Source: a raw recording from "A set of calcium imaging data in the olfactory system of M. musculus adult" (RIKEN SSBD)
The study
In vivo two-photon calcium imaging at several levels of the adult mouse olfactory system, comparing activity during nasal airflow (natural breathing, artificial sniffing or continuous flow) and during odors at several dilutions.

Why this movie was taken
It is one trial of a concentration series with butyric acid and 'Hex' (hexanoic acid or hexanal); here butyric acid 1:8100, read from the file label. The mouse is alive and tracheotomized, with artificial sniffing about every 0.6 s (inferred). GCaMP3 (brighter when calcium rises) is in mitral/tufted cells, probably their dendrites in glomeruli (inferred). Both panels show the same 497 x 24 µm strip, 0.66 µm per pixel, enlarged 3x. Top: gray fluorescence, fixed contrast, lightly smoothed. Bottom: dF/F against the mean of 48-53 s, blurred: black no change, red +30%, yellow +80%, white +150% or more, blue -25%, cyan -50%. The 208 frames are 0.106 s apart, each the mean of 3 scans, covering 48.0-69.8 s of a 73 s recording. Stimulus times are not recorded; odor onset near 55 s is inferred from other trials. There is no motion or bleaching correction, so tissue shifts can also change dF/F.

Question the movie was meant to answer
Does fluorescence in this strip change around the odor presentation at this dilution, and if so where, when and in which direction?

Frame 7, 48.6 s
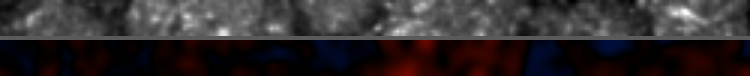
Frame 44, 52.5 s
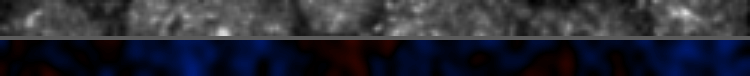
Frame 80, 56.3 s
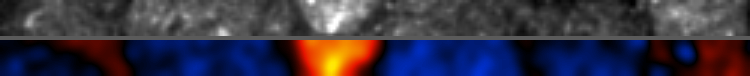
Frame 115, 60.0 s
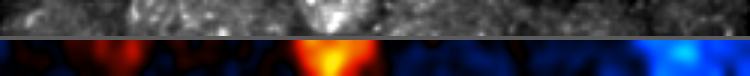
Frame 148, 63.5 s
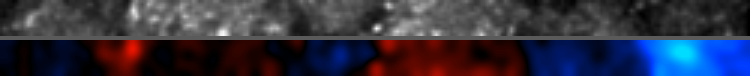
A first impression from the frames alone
One process turns negative before the rest of its glomerulus. Seen: at 56.0 s most of the far-end domain is still clearly elevated, but a spot on its brightest process is already near zero. At 56.3 s that spot is below baseline while much of the surrounding tuft is near or slightly above it. The same spot becomes the deepest part of the later suppression (about -45%), and the bright process is no longer distinguishable by 57.3 s. Inference: tufts of different mitral or tufted cells in one glomerulus may silence at different times, with the most tonically active one going first. A small depth shift moving this process out of focus would look similar.

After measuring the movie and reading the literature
Bright dendrite dips first, mostly a baseline effect
In three of three butyric acid trials in one mouse, the brightest dendrite of one odor-processing cluster fell below its resting level about 0.3 s before its surroundings, mostly because its signal falls further relative to how much it rises, and not clearly because it switches off first.

What could not be tested comes first: there is no z-stack, static label or raw detector signal, the process was not traced to a cell, and everything concerns one process in one glomerulus of one mouse.

Butyric acid excites this glomerulus for about a second and then suppresses it to the end of the movie. The first reader saw its brightest process turn negative early. That is real: at 56.3 s the spot is at -12% and the tuft at +8%. It repeats in 3 of 3 butyric acid trials, with a zero-crossing lead of 0.26-0.31 s, and no other patch among 21 crosses earlier. It is absent in 2 of 2 Hex trials, but the glomerulus did not shut off there, so that is a weak control. Lateral movement is at most one display pixel.

The claim that the process silences first is much weaker. When a signal crosses baseline depends on how far it rises and will fall, not only on when it falls. The spot falls about twice as far as the tuft from a similar or slightly smaller peak. Giving it the tuft's exact time course with its own peak and floor yields 55-72% of the lead, whichever floor or peak is chosen. The remaining half-decay lead is 0.04, 0.09 and 0.11 s, about one frame or less, above zero in two of three trials. On this measure 5, 3 and 2 of 21 patches precede the spot.

Scaling is not everything. Before odor the spot follows the tuft at a fixed ratio without lag; from odor onset it drops below that relation in 3 of 3 trials, fully before the fall only in the main trial. Its contrast against the surround still rises, to 1.30-1.46 of baseline against a doubling of the surround, then falls to about 0.2. So the two regions carry different mixtures of resting and odor-driven signal. That the bright process is a tonically active mitral or tufted dendrite is inference. Brighter patches elsewhere in the tuft also cross earlier (rho 0.65-0.73, 15 patches), and tend to half-decay earlier (0.59, 0.70, 0.40).

Averaging three scans limits timing to about a frame, the 4 um blur mixes process and haze, and a GCaMP3 or detector ceiling could lower the spot's peak. These could produce the small residual lead or part of the onset deficit; averaging alone would not create the opposite signs.

The nearest paper opened, PMC6597857, already reports timing spread of tens of ms among sister tufted cells and baseline-dependent detection of suppression; PMC5890244 reports mixed polarity among sisters. What is left is a repeatable example within one tuft. The probable source paper could not be read.

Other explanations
1) This process truly silences first (first reader). For: residual half-decay lead, same sign 3/3, above zero in 2/3; brightness relates to half-decay in other patches too (rho 0.59, 0.70, 0.40). Against: at most about one frame; not separable from zero in main; 2-5 of 21 patches half-decay earlier than the spot in every trial. About 15%.
2) GCaMP3 or detector ceiling holding down the spot's peak. For: the onset deficit is largest near peak, as a ceiling would give; raw saturation cannot be tested. Against: with the same underlying calcium course a fixed monotonic ceiling cannot put the spot below and the tuft above baseline together, and the later deficit of 0.10-0.18 persists at the floor. About 10% as main cause; plausible contributor.
3) Focus or lateral shift. Against: best shift at most one display pixel (0.66 um) in all segments, left-segment correlation at least 0.92; recurs at one place in 3/3 butyric acid trials. Depth shift was not tested with a z-stack or static label. About 3%.
4) Haze, blur and averaging. A constant offset cannot move a zero crossing; odor-driven haze adds to every region and changes the amplitude ratios. About 2% alone, part of the best explanation.

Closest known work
Nearest opened: PMC6597857, two-photon GCaMP6f with artificial inhalation. Same: sister superficial tufted cells of one glomerulus differ in onset latency (SD about 45 ms), and detecting suppression depends on baseline activity. Differs: cell bodies and onset. Left as new: a repeatable example, in one tuft, of resting brightness ordering the zero crossings during shut-off.
PMC5890244 (opened): sister M/T cells of the M72 glomerulus give mixed excitatory and inhibitory responses; spikes in awake mice, no dendrites.
PMC8059884 (opened): excitation then suppression in 3.5% of glomerulus-odor pairs (glutamate); whole glomeruli.
PMC13116878 (opened): basal activity differs between glomeruli, not within one.
PMC11908152, PMC3610170: abstract only, not opened.

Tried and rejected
Could not be run: z-stack, calcium-insensitive label, raw detector values, tracing the process to a cell, other mice.
Went against a timing reading: main-trial half-decay interval includes zero; 5, 3, 2 of 21 patches half-decay before the spot; contrast-only half-decay leads of 0.00, 0.12, 0.21 s are noisy.
Went against my earlier reading: rebuilt contrast does rise at onset to 1.30-1.46 of baseline, so 'not recruited' is withdrawn; the deficit is complete before the fall only in main. Went against pure scaling: 28-45% of the lead unexplained.
Rejected: drift (first attempt failed on software); a pre-odor sniff lag (0 to -0.1 frame); constant offset (reasoning).
The 348-pixel correlations of a check are not independent because of the blur; replaced by 21 patches.

